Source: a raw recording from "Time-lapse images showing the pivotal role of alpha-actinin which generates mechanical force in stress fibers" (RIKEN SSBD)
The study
The authors use mouse C2C12 myoblasts expressing either an shRNA against all four isoforms of the actin crosslinker alpha-actinin (a knockdown) or a non-targeting control shRNA. The dataset holds confocal time-lapses of stress fibers, FRAP of GFP-actin, and phase-contrast migration movies on glass or on soft (2.3 kPa) polyacrylamide gel.

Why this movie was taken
It is one of several control recordings in a single-cell migration assay, made for comparison with knockdown cells and between substrates. Live cells expressing the non-targeting shRNA were seeded sparsely on fibronectin-coated glass and grown overnight. Grey is phase contrast (37 C, 5% CO2); there is no fluorescent marker. 25 frames, 10 min apart, 0 to 240 min; 0.441 µm per pixel, field 353 x 265 µm. No stimulus or drug is recorded. Of 7 focal planes 2 µm apart, one plane, the sharpest overall, is shown throughout, so material at other heights may be blurred. Contrast is fixed and bright halos can clip; there is no drift or background correction. Field-wide brightness changes are probably instrumental, and stationary blurred rings or shading are probably out-of-focus material or optics (both inferred). This recording was not chosen for what it shows and may be uneventful.

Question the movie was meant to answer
How, if at all, do control cells move and change shape on glass over four hours?

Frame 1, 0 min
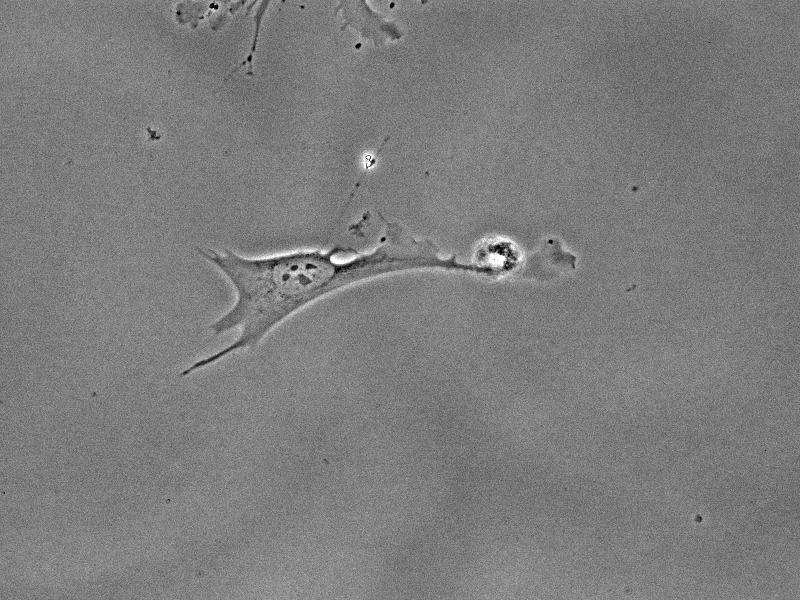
The cell in the middle of the field is a control myoblast, spread and strongly polarised on fibronectin-coated glass. Such cells normally crawl by polymerising actin to push out thin lamellae, gripping fibronectin through integrin adhesions, and using myosin II on stress fibers to pull the body forward and release the rear. Alpha-actinin bundles the actin in those fibers and accumulates in adhesions as they mature [PMC3312244]. Because this cell should keep its alpha-actinin, it sets the baseline for movement and shape on a stiff surface that resists pulling.

The cell already appears to be under tension: its edges curve inward between pointed corners, as expected when a contractile cortex is strung between firm attachments, though neither stress fibers nor adhesions are resolved here. The flat interphase nucleus, with several dark nucleoli, sits in the broad end, which bears several pointed extensions. From the nucleus a process of roughly 60–70 µm tapers away, with thin, ragged lamella along one side. Its tip meets a rounded, granular, refractile body, probably a dying cell or debris, and a thin sheet beyond it may belong to either. Both ends carry protrusions, so a single frame cannot tell which one leads. A thin strand, perhaps an old retraction fiber, already lies on the glass beside the cell, with a small refractile particle on it. Parts of other cells enter at the field's edge.

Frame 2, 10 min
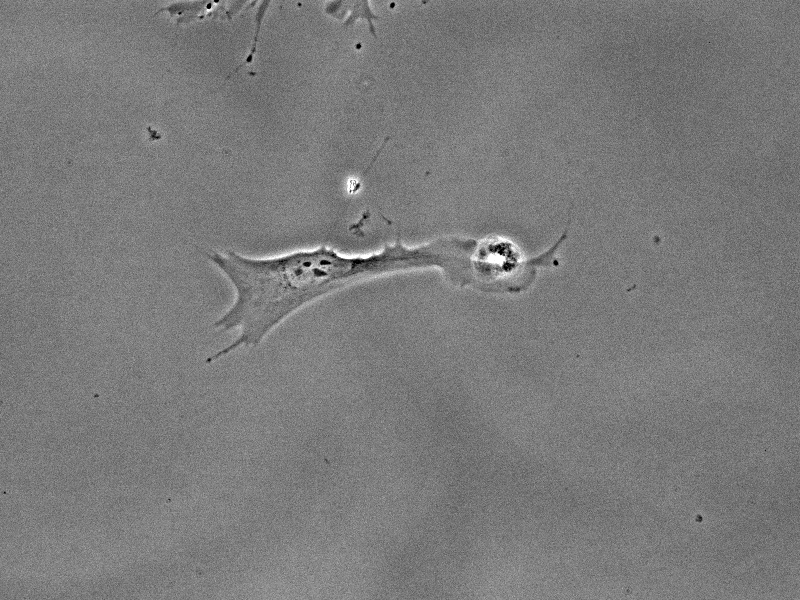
The cell is shifting toward its tapered end, which now looks like the probable front. Around the stationary refractile body, the narrow process has spread into a thin, flat lamella that reaches along one side of it, probably by branched actin growth with new integrin contacts on fibronectin. The sheet beyond the body has narrowed to a pointed extension. It now looks more like part of this cell's front passing around or under the body, though the junction is hidden by glare.

The ragged lamella along the process has withdrawn, leaving a short strand on the glass, probably a retraction fiber. At the broad end, the longest extension has shortened by about 12 µm while the neighbouring corners have moved little, suggesting that some rear adhesions release before others. The nucleus has moved about 6–7 µm toward the process, consistent with actomyosin pulling the body forward. One interval cannot yet establish persistent migration.

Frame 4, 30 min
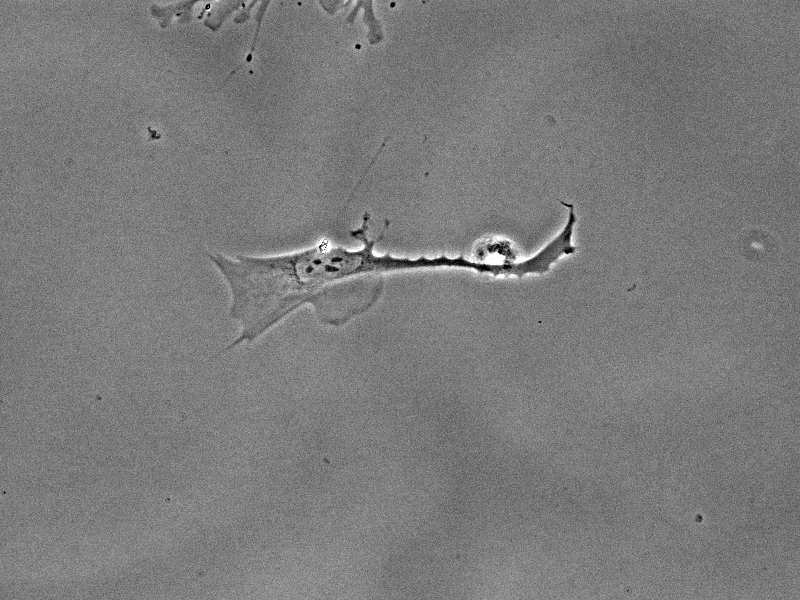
The front expands and then contracts, while a new protrusion opens on the cell's flank. By 20 min the pointed extension beyond the refractile body has broadened into a thin fan with a dark, probably ruffling edge. By 30 min it has narrowed to a dark, scalloped, curved sheet with tip advance of under 10 µm, and the process behind it is a thin, dense cord. Myosin II tension gathering cytoplasm between surviving adhesions could explain this. The cord now passes continuously along the body, which strengthens the view that the front belongs to this cell.

Between 20 and 30 min a thin lamella about 30 µm wide spreads roughly 18 µm from the side of the cell near the nucleus, a speed typical of actin-driven protrusion. Two protrusions may now compete. The nucleus creeps only about 4–5 µm frontward and the rear corners mostly hold, so net translocation lags behind edge activity. The small refractile particle, possibly a cell fragment, has travelled roughly 25 µm to the cell's edge by 20 min and stayed there. It kept close to the line of the thin strand already on the glass at 0 min, so the particle did not lay that strand down; perhaps it was drawn in along it.

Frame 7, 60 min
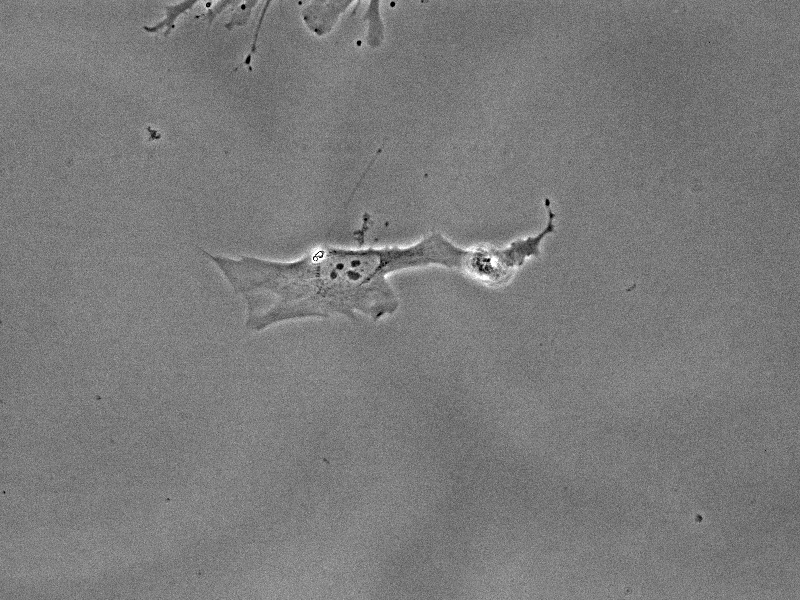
The cell gives up most of its far front and rebuilds protrusions closer to the nucleus. By 40 min the sheet beyond the refractile body has collapsed into a thin, beaded, curved strand, probably cytoplasm retracting along a few remaining adhesions, so the earlier idea of a single advancing front is weakened. A small ragged sheet reappears beside the body by 60 min, and the body itself shifts about 5–6 µm cellward, suggesting that it is attached to the cell and being pulled.

Meanwhile the dense process sprouts short spikes, opens a thin ruffled lamella by 50 min, then tightens to one pointed corner with concave edges. This fits actin-driven spreading followed by myosin II tension between surviving adhesions. The flank lamella extends frontward, then shows a dark fold, probably a ruffle.

The nucleus advances about 10 µm. One rear corner moves in by roughly 15 µm while the other holds, so incomplete rear release probably still limits translocation.

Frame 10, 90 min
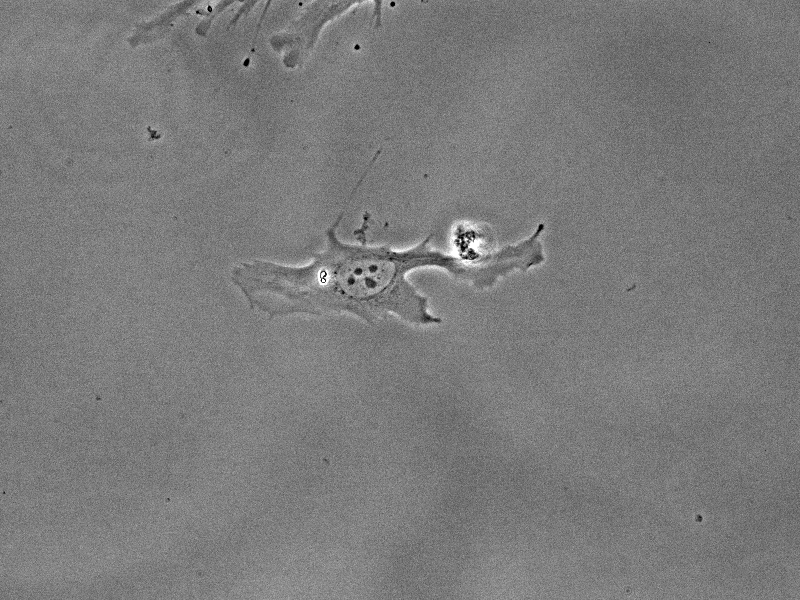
The cell's rear is now following more fully, so protrusion is being turned into modest net movement: the nucleus advances about 8 µm frontward, and the rearmost corner, which had held until now, retracts by about 17 µm, while the other draws in by about 8 µm. Rear adhesions are therefore yielding, probably to sustained myosin II tension.

The distal process thickens into a dark, hooked bulb by 70–80 min, then by 90 min has flattened again into a thin, ragged lamella, as if gathered cytoplasm had respread on new adhesions. The earlier statement that the cell gave up its far front was premature. The refractile body has slipped aside, mostly after 80 min, exposing a continuous process and confirming that this front belongs to the cell.

The flank lamella extends some 20 µm frontward, breaks into ragged lobes, then tightens to a dark-tipped point. Opposite it, a new horn meets the old strand, perhaps because the cell is reusing a retraction fiber. Several protrusions still compete.

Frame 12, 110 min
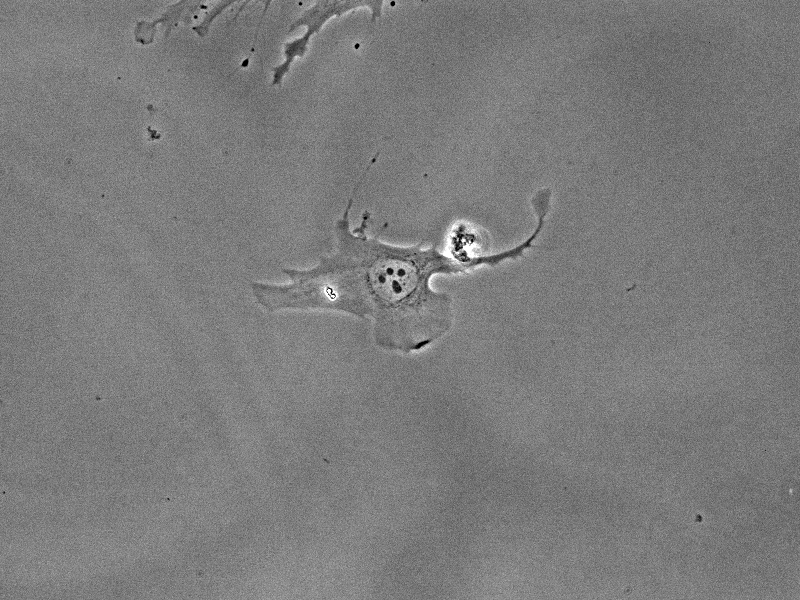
The cell puts most of its new spreading into the flank beside the nucleus, while both ends narrow. The dark-tipped point there reopens into a small fan by 100 min, then a smooth lamella about 35 µm wide, reaching roughly 14 µm sideways. A thick dark fold at its edge is probably a ruffle, where protruding membrane failed to adhere and lifted.

The distal process contracts from ragged lamella to a dense cord. Its forked tip grows a thin sideways spike by 100 min, which widens into a small paddle as the other branch withdraws, so this end survives but steers away from the cell axis.

The rear draws in by about 9 µm and narrows by roughly half, consistent with adhesion release under myosin II tension. The nucleus advances about 11 µm, mostly before 100 min, and rounds up, perhaps because side spreading eases lengthwise tension. Calling the tapered end the sole front now looks doubtful: the flank may redirect the cell.

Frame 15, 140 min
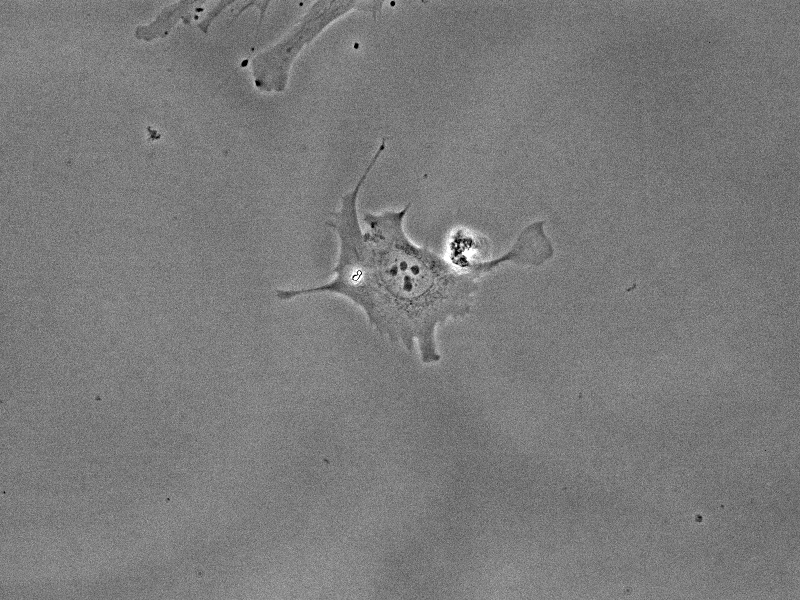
The cell turns from an elongated shape into a star, sending its spreading sideways rather than along one axis. The broad rear thins to a narrow tail by 120–130 min, but its tip slides in only about 10 µm. Probably myosin II draws cytoplasm inward while the last adhesions hold.

That cytoplasm may feed the sides. Opposite the flank, the horn widens into an arm by 130 min, then extends as a thin process along the old strand to its bead, strengthening the idea that a retraction fiber is being reused. A second horn forms beside it, with lamella reaching the debris between. The flank loses its fold, fills the notch beside the distal process by 130 min, and becomes serrated with one foot-like extension, probably where local adhesions resist retraction.

The distal paddle withdraws by 120 min, and a new fan opens by 140 min nearer the original axis, so my earlier reading of steering away was premature. The nucleus moves only about 7 µm, as expected when protrusions pull in competing directions.

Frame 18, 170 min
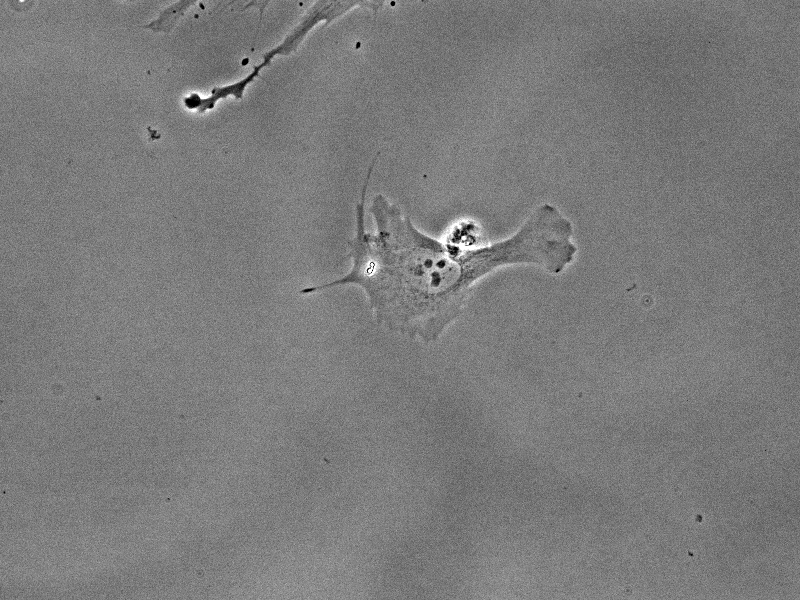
The cell is recovering its long axis: the distal fan becomes the dominant front and the competing arms shrink. The fan broadens by 150 min, ruffles along one edge at 160 min, and ends about 10 µm farther out, while its thin stalk thickens into a wide, fibrous-looking process. Adhesions under this fan are probably holding, letting cytoplasm and actin bundles fill in behind. The nucleus barely moves until 160 min, then advances about 9 µm toward the process within 10 min, coming up against the refractile body. This is consistent with actomyosin pulling once the front is anchored.

The tail tip slides in steadily, about 11 µm in all, and condenses to a dark bead. The arm on the old strand loses its bead and thins, the flank retracts its foot, and the second horn only fluctuates. My suggestion at 110 min that the flank might redirect the cell now looks less likely.

A neighbour's broad lamella extends until 160 min, then by 170 min has narrowed to a dense cord, yet its tip, now a rounded bulb, lies roughly 15 µm farther out. Abrupt sideways collapse is therefore not peculiar to the central cell, and need not mean that the tip has lost its hold.

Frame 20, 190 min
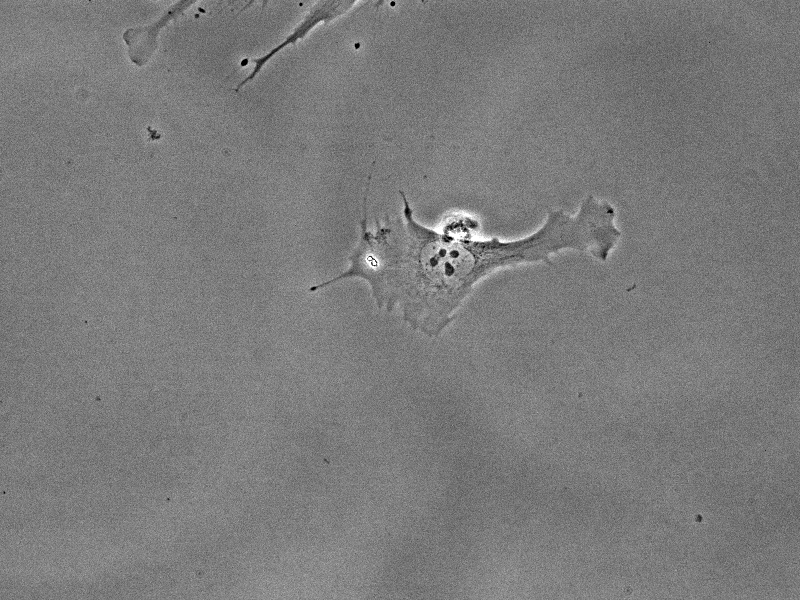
The cell is committing to the distal fan as its front, and the body follows more slowly. Its tip advances about 7 µm by 180 min, when dark folds, probably ruffles, line the leading edge. It then advances roughly 12 µm more by 190 min, becoming lobed and notched. Behind it the process lengthens and keeps its fibrous texture, perhaps from actin bundles linking front adhesions to the body. The nucleus shifts about 7 µm, partly frontward and partly sideways, toward the side where the refractile body sits, so the cell mainly stretches.

The competing arms keep shrinking: the one on the old strand thins to a beaded thread, while the blunt second horn breaks into spikes by 180 min. By 190 min a dark-beaded point projects nearby, probably cytoplasm gathered at a stubborn adhesion. The tail bead slides in only about 4–5 µm and the flank corner holds, so rear attachment probably still limits translocation.

The neighbour's bulb-ended process withdraws about 25 µm by 180 min, then thins, as another neighbouring process spreads a new fan.

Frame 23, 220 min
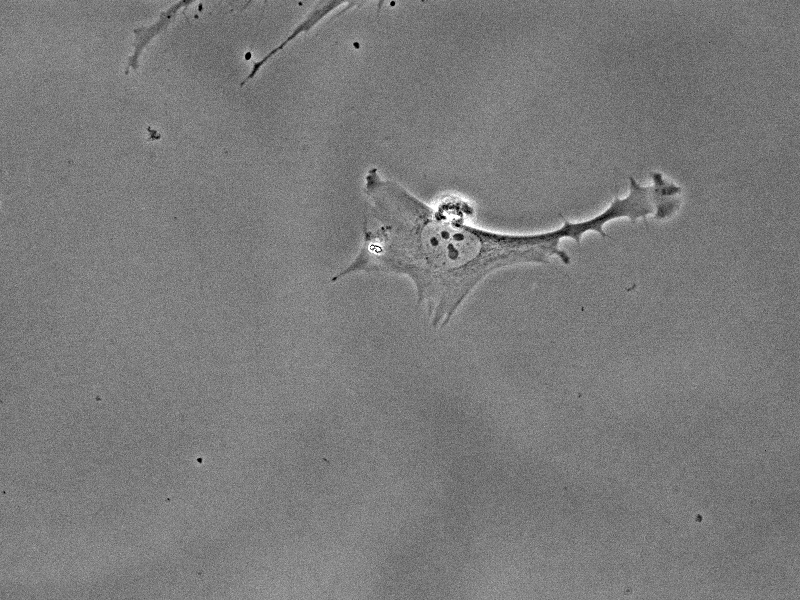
The cell commits further to the distal front but is still stretching rather than translocating. The front fan advances fairly steadily, about 30 µm in 30 min (roughly 1 µm/min), continually ruffling and re-lobing, as expected of actin-driven protrusion with partial adhesion. From 210 min the process behind it narrows into a dense cord edged by concave arcs and short spikes, including a blunt foot left beside the broader base. Contractile tension probably draws in the membrane between surviving adhesions while cytoplasm leaves the former lamella.

The tail bead slips in about 10 µm, mostly by 200 min, so rear attachment yields only partly. The nucleus shifts about 8 µm, almost entirely sideways, and the refractile body against it moves the same way by a similar amount. The body is therefore probably attached to the cell and carried with it. The flank tightens into a spiked point.

My statement that the competing arms were shrinking was premature: the beaded point reopens as a lamella by 200 min, fills the gap to the old strand by 210, then tightens to a dark-tipped corner. This rearward spreading may oppose forward pull.

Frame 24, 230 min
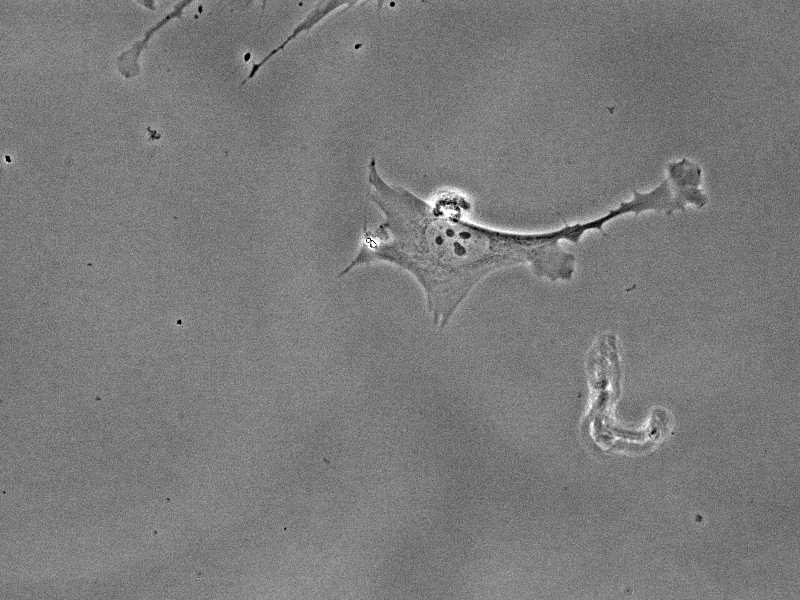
The cell keeps extending its distal front, but it also reopens protrusion close to the body, so forward spreading is no longer confined to the tip. The front fan advances about 11 µm, still near 1 µm/min, and stays lobed, while the cord behind it remains dense and concave-edged. The blunt foot near the cord's base, which I treated as left behind, opens into a ruffled lamella about 20 µm wide, probably by renewed actin growth from a surviving adhesion.

At the rear, the sheet between the dark-tipped corner and the tail gives way, leaving a concave notch bridged by a thin strand. That corner lengthens slightly, while the tail tip draws in only about 3 µm and the nucleus advances 2–3 µm. Tension probably clears rear membrane faster than it breaks the anchors, so the cell still mainly stretches.

A neighbour's pointed tip also respreads into a paddle. The large L-shaped object, absent 10 min earlier, arrived too fast to have crawled and is probably drifting debris.

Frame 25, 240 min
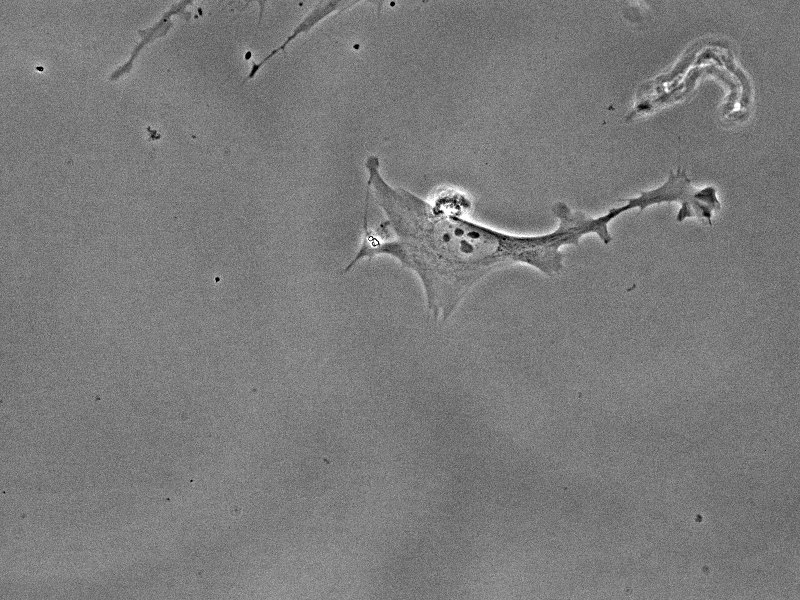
The control myoblast keeps its long axis, but its front slows and its spreading scatters along the process. The distal tip gains only about 6 µm while the broad fan breaks into dark, wedge-shaped lobes with spikes at its base. Membrane is probably folding and pulling back between patchy adhesions as myosin II tension overtakes actin growth.

Behind it, the reopened lamella loses its outer edge but gains granular cytoplasm at its base, a new rounded paddle appears on the opposite side, and a dark-tipped foot lengthens. The process widens here with fibrous streaks, perhaps actin bundles. The nucleus advances about 3–4 µm and the tail draws in about 3 µm, while the rear corner holds and blunts, so anchorage there probably still limits translocation.

A neighbour's paddle also collapses to a narrow tip. The large object has moved over 100 µm and changed shape, supporting drifting debris.

Over four hours, this one cell moves slowly frontward through repeated cycles of spreading and collapse.

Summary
This control myoblast moves by repeatedly pushing out thin lamellae, keeping some and pulling back the rest, while its body follows. Actin growth, fibronectin adhesions and myosin II tension probably drive this, but none is resolved here. Fibroblasts likewise migrate discontinuously, with transient front protrusions and abrupt tail retractions [PMC10881163]. At 0 min the cell is polarised and about 180 µm long. By 40 min its distal front has collapsed to a beaded strand and a flank lamella competes with it. From 60 to 110 min the rear draws in and the nucleus advances.

At 140 min the cell is a star about 120 µm across from tail to front, with arms on several sides. It then commits to the distal front, which extends nearly 80 µm by 240 min while the nucleus moves about 30 µm, stretching the cell to roughly 170 µm. Rear attachments yield only gradually. In the last 20 min spreading scatters along the process and the front breaks into lobes. Neighbouring processes also spread and collapse abruptly.

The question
The movie answers partly: it shows clearly how one control cell behaves, but cannot represent the population. The nucleus travels about 73 µm in four hours, roughly 0.3 µm/min, in a fairly consistent direction (compare 0, 60, 140, 190 and 240 min). In two other control recordings on glass, the nucleus of one central cell ended only about 36 and 22 µm from its start, so controls differ widely. My repeated emphasis on stretching over translocation suited single intervals better than the whole movie. The cell changes from elongated (0 min) to stellate (140 min) and back to elongated (190–240 min), with front, flank and rear edges that spread and retract between pointed, apparently anchored corners. Without knockdown or soft-gel cells, nothing here shows what alpha-actinin or stiffness contributes.

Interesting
1. The refractile body starts at the distal process and ends against the nucleus (0, 60, 140, 240 min). It moves about 17 µm rearward over the glass by 140 min, mostly between 50 and 90 min, then about 18 µm more, mainly sideways. Most of the closing of the gap comes from the nucleus, which advances about 47 µm by 140 min; from 170 min the two move sideways together. The body may be tethered and carried by retrograde actin flow, or dragged as the cell moves. The movement is certain, the mechanism is not. Test: track fibronectin-coated and inert beads on cells with labelled actin, with and without myosin inhibition.

2. A new arm follows a strand already present at 0 min, and by 140 min ends at a bead at its far end. Earlier a refractile particle approached the cell close to the strand's line (0–20 min), and a bead slid about 6 µm cellward along it (90–120 min). The cell may reuse retraction fibers as adhesive tracks, as daughter cells do when they respread after division [PMC7614879]; I am moderately confident. The strand's origin is unknown. Test: label membrane and integrin, then cut strands by laser or micropattern lines.

3. The cell shortens, then re-elongates, and its front outruns the nucleus after 140 min. This could be a cycle set by rear release, but one cycle is weak evidence. Test: longer recordings of many cells with paxillin imaging and local rear detachment.

